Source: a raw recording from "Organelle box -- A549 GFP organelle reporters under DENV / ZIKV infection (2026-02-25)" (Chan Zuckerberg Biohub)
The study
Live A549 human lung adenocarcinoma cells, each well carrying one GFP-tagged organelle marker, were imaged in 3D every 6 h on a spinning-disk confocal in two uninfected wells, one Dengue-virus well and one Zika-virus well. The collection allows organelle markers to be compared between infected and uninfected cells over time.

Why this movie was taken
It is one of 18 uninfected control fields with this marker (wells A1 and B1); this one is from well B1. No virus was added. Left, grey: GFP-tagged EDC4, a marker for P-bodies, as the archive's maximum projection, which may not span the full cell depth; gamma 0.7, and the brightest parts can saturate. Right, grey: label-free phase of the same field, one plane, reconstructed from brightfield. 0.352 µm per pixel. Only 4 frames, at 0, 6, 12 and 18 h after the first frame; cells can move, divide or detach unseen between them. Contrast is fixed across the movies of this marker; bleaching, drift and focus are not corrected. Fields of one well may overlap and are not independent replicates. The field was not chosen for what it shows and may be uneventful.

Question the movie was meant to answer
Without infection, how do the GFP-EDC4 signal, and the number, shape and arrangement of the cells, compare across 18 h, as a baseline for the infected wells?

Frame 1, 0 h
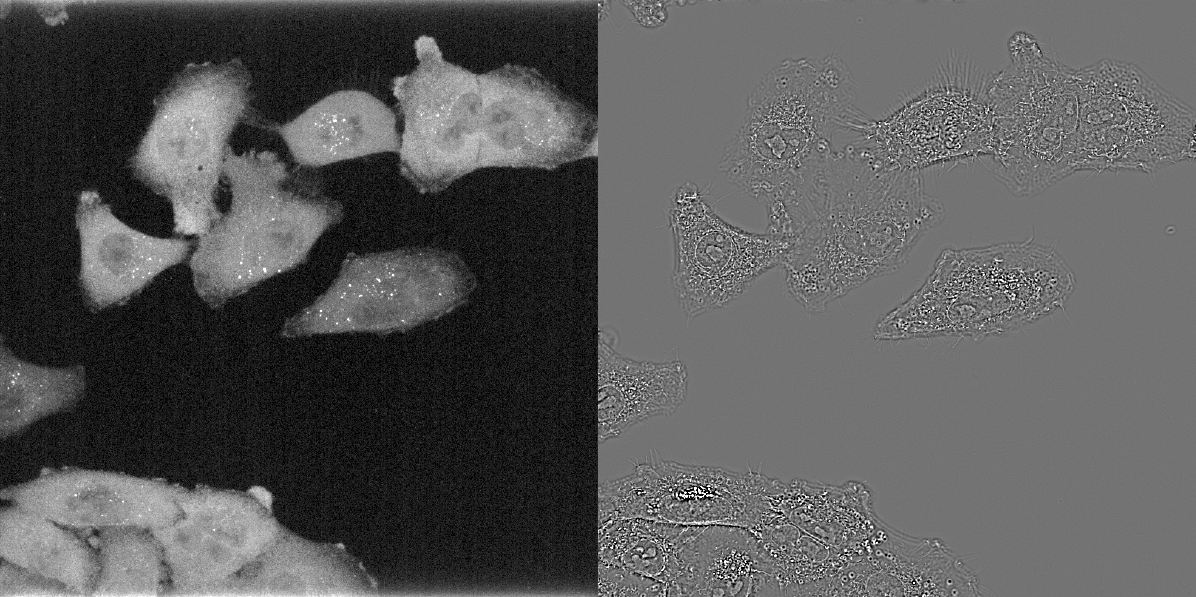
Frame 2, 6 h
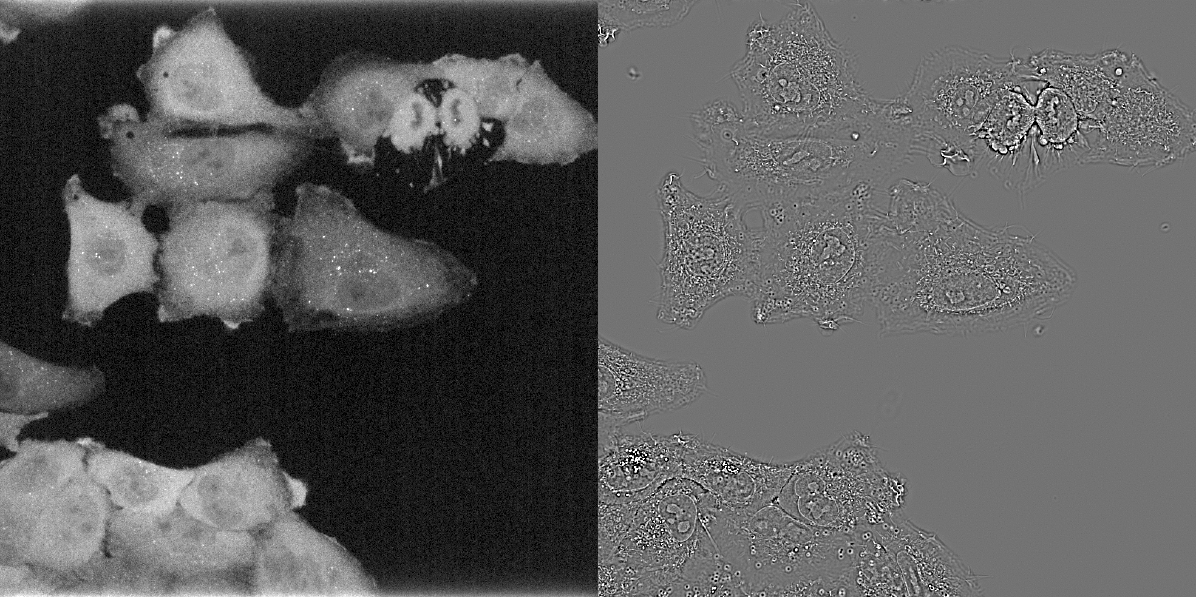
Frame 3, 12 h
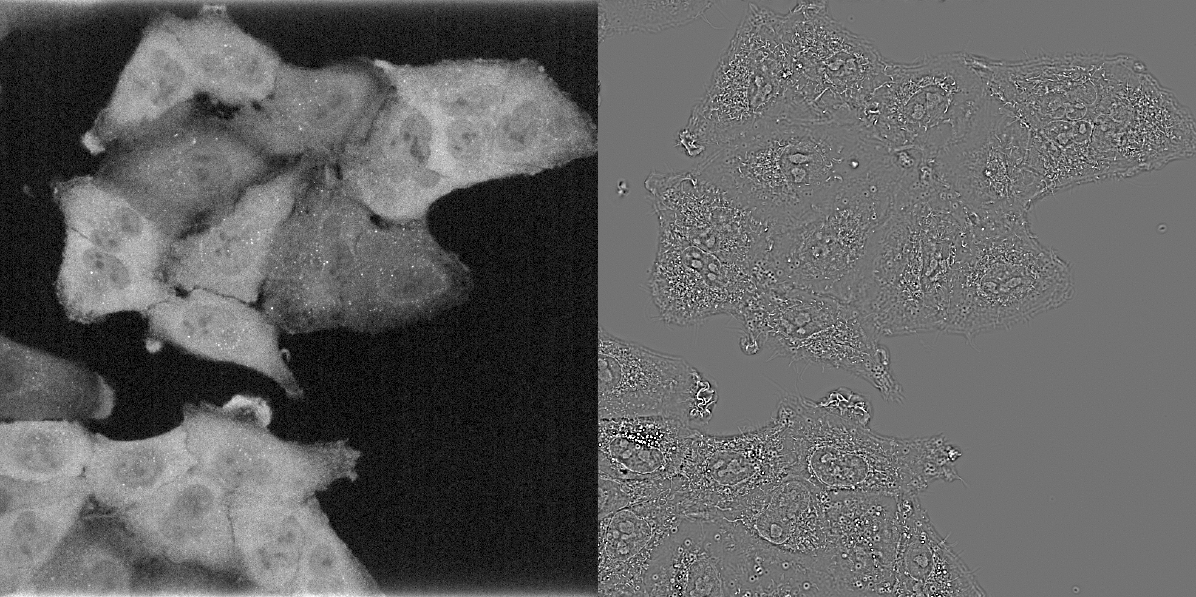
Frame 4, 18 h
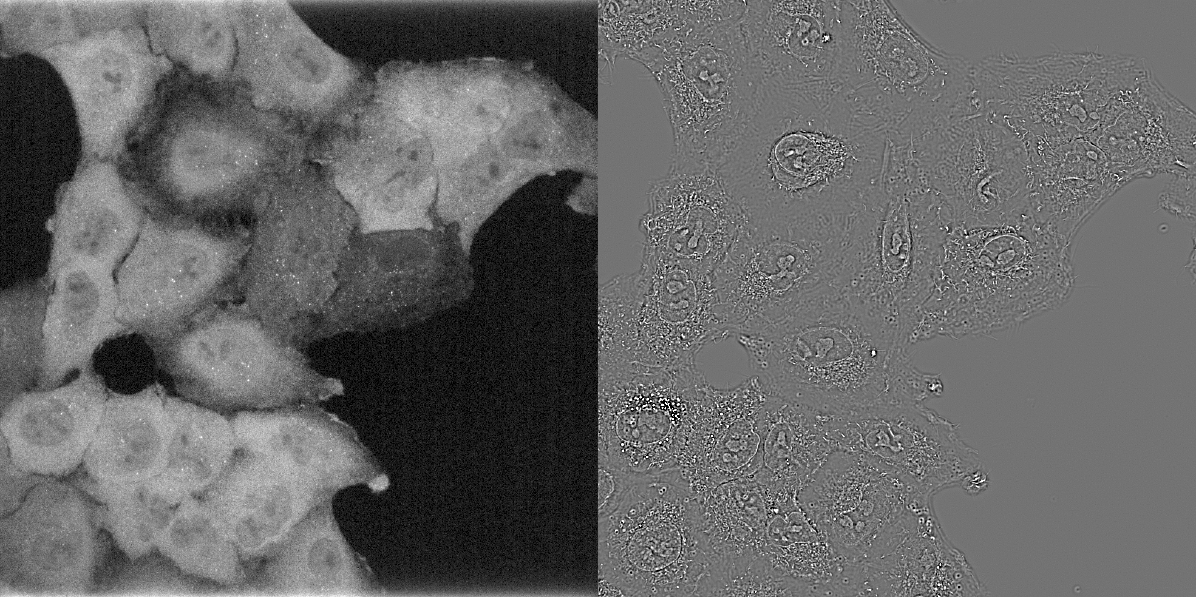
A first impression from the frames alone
The two dimmest EDC4 lineages are P-body-rich at the start. At 0 h the isolated cell and the left-margin cell both have low diffuse EDC4-GFP yet carry conspicuous bright puncta, while several bright cells of the lower patch have almost none. Both territories are still occupied by dim cells at 18 h, after their bright puncta have faded, so dimness looks like a stable lineage trait and P-body load a changing state. Simple concentration-driven condensation would predict more condensate where the scaffold is more abundant. Inference: assembly may be limited by available RNA, DCP1A or DDX6, or by translation state, rather than by tagged EDC4. Rivals: puncta are easier to see on a dim background, flat cells look dim, and the tagged fraction may differ from total EDC4.

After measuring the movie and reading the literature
Dim EDC4 cells with many P-bodies: no rule
In this one field the two faintest of 13 cells started with many bright P-bodies, but in three other uninfected fields only 4 of the 10 faintest cells had more P-body signal than their field's typical cell, so no link between low EDC4 and P-bodies is shown, although a weak one cannot be ruled out.

The decisive tests cannot be run here: total EDC4, RNA, DCP1A, DDX6, translation state and cell-cycle phase are not imaged, and the test of level against puncta came out non-significant and underpowered.

P-bodies are cytoplasmic RNA-protein condensates with EDC4 as a scaffold. The reader saw that the two dimmest GFP-EDC4 cells carried conspicuous P-bodies while brighter lower-patch cells had few, and inferred that something other than EDC4 limits assembly.

What is seen: the two dimmest of 13 cells rank second and third for punctate signal per area; four of five lower-patch cells have almost none. Equal recovery of implanted puncta rules out contrast as the main reason here. Both territories stay at roughly 0.4-0.7 of field median for 18 h. In this movie the dimmest third of cell area is the richest in 4 of 4 frames, which favours the reader locally. Identity between frames and the division are inferred.

It does not generalise clearly. In three other uninfected fields 4 of 10 dimmest-quartile cells exceed their field median, and the within-field correlation is -0.14 (46 cells, CI -0.43 to 0.18). One cell as dim as the named ones has a single punctum in each of four frames. The sign is weakly negative in pooled tests (n 62 rho -0.32, p 0.011, with near-saturated cells), and power for r -0.3 is only 49%. A modest inverse relation therefore survives as a possibility. In the main field crowding is confounded with dimness, but free edge predicts nothing in the other fields, so crowding is not shown as a cause.

The lineage halves differ. Level persisted in all five territories followed (four dim, one bright), though these were hand-picked. Fading is not special to dim lineages: punctate signal per area fell 3.7- to 12-fold in four of four uninfected fields, in both the dim and bright thirds. One dengue field did not fade. The cause is untested.

Could the data handling produce it? Maximum projection makes thin cells look dim and keeps puncta, and may miss depth, so it could create a false inverse relation; controlling area did not remove the weak trend. Gamma and clipping matter only for the near-saturated cells.

Nearest opened work: P-body number follows the cell cycle without memory across division (PMC3534667), and EDC4 overexpression does not restore P-bodies without DDX6 or LSm14a (PMC9987799). That EDC4 level alone fails to set P-body load would not be new. The record reports nothing on this.

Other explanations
1. Real weak inverse relation, because RNA, DDX6, LSm14a, DCP1A or translation limits assembly: about 15-20% for the relation; the mechanism is untested (none of these is imaged). For: consistent weak negative sign, and low power. Against: counts above.
2. Geometry or cell cycle, about 15%, may coexist: spread cells look dim in projection, and P-bodies are more numerous in S/G2 (PMC3534667). The isolated cell appears as two by 12 h, so it was plausibly in S/G2. Controlling area leaves r -0.25, p 0.07, against area alone. Phase cannot be measured.
3. Detection bias, about 5%: implants recovered equally in dim and bright halves of the other three fields (0.83/0.85, 0.86/0.82, 0.86/0.85). Real only for near-saturated cells.
4. Fading as a trait of dim lineages: not supported. Net punctate signal falls between 0 and 18 h in the dim and in the bright third of all four uninfected fields (8 of 8 comparisons; late values of field 2_3 are below noise). Cause unresolved: bleaching, handling, crowding or medium. One dengue field did not fade (1136, 697, 1446, 1226), arguing weakly against bleaching alone.

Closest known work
Nearest: PMC3534667 (passages opened): in U2OS cells P-bodies rise in number toward S/G2, dissolve in mitosis, daughters have fewer, and number is not remembered across division. Same: P-body load as a changing state. Differs: GFP-Dcp1a and anti-Hedls, no relation to EDC4 level. Left as new: only an unproven weak inverse trend.
PMC9987799 (passages opened): overexpressed GFP-EDC4 does not restore P-bodies after DDX6 or LSm14a depletion. Same: EDC4 amount alone does not set assembly. Differs: perturbation, not natural variation.
PMC8289413 (passages opened): in multicomponent condensates the threshold depends on several components. Differs: simulation.
PMC4284759 (passages opened): leucine starvation or rapamycin raises Edc4 protein. Differs: T cells, blots.
PMC6642089 (abstract opening only): RNA seeds artificial condensates in cells.

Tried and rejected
A noise-scaled threshold (5 local SDs) was dropped because noise grows with brightness and would favour dim cells. The unstratified pooled correlation was replaced by within-field ranks with permutation, without near-saturated cells; thresholds 90 and 160 agree. The free-edge score in a check was invalid (masking bug); redone in a check, where it failed outside the main field. Brightness strata mix thin cell margins with dim cells. Late counts of field 2_3 fall below the inverted-peak noise (52 v 89) and are not trusted. 'Coincidence' was lowered from 75% to 60% after the power check. No multiple-testing correction.

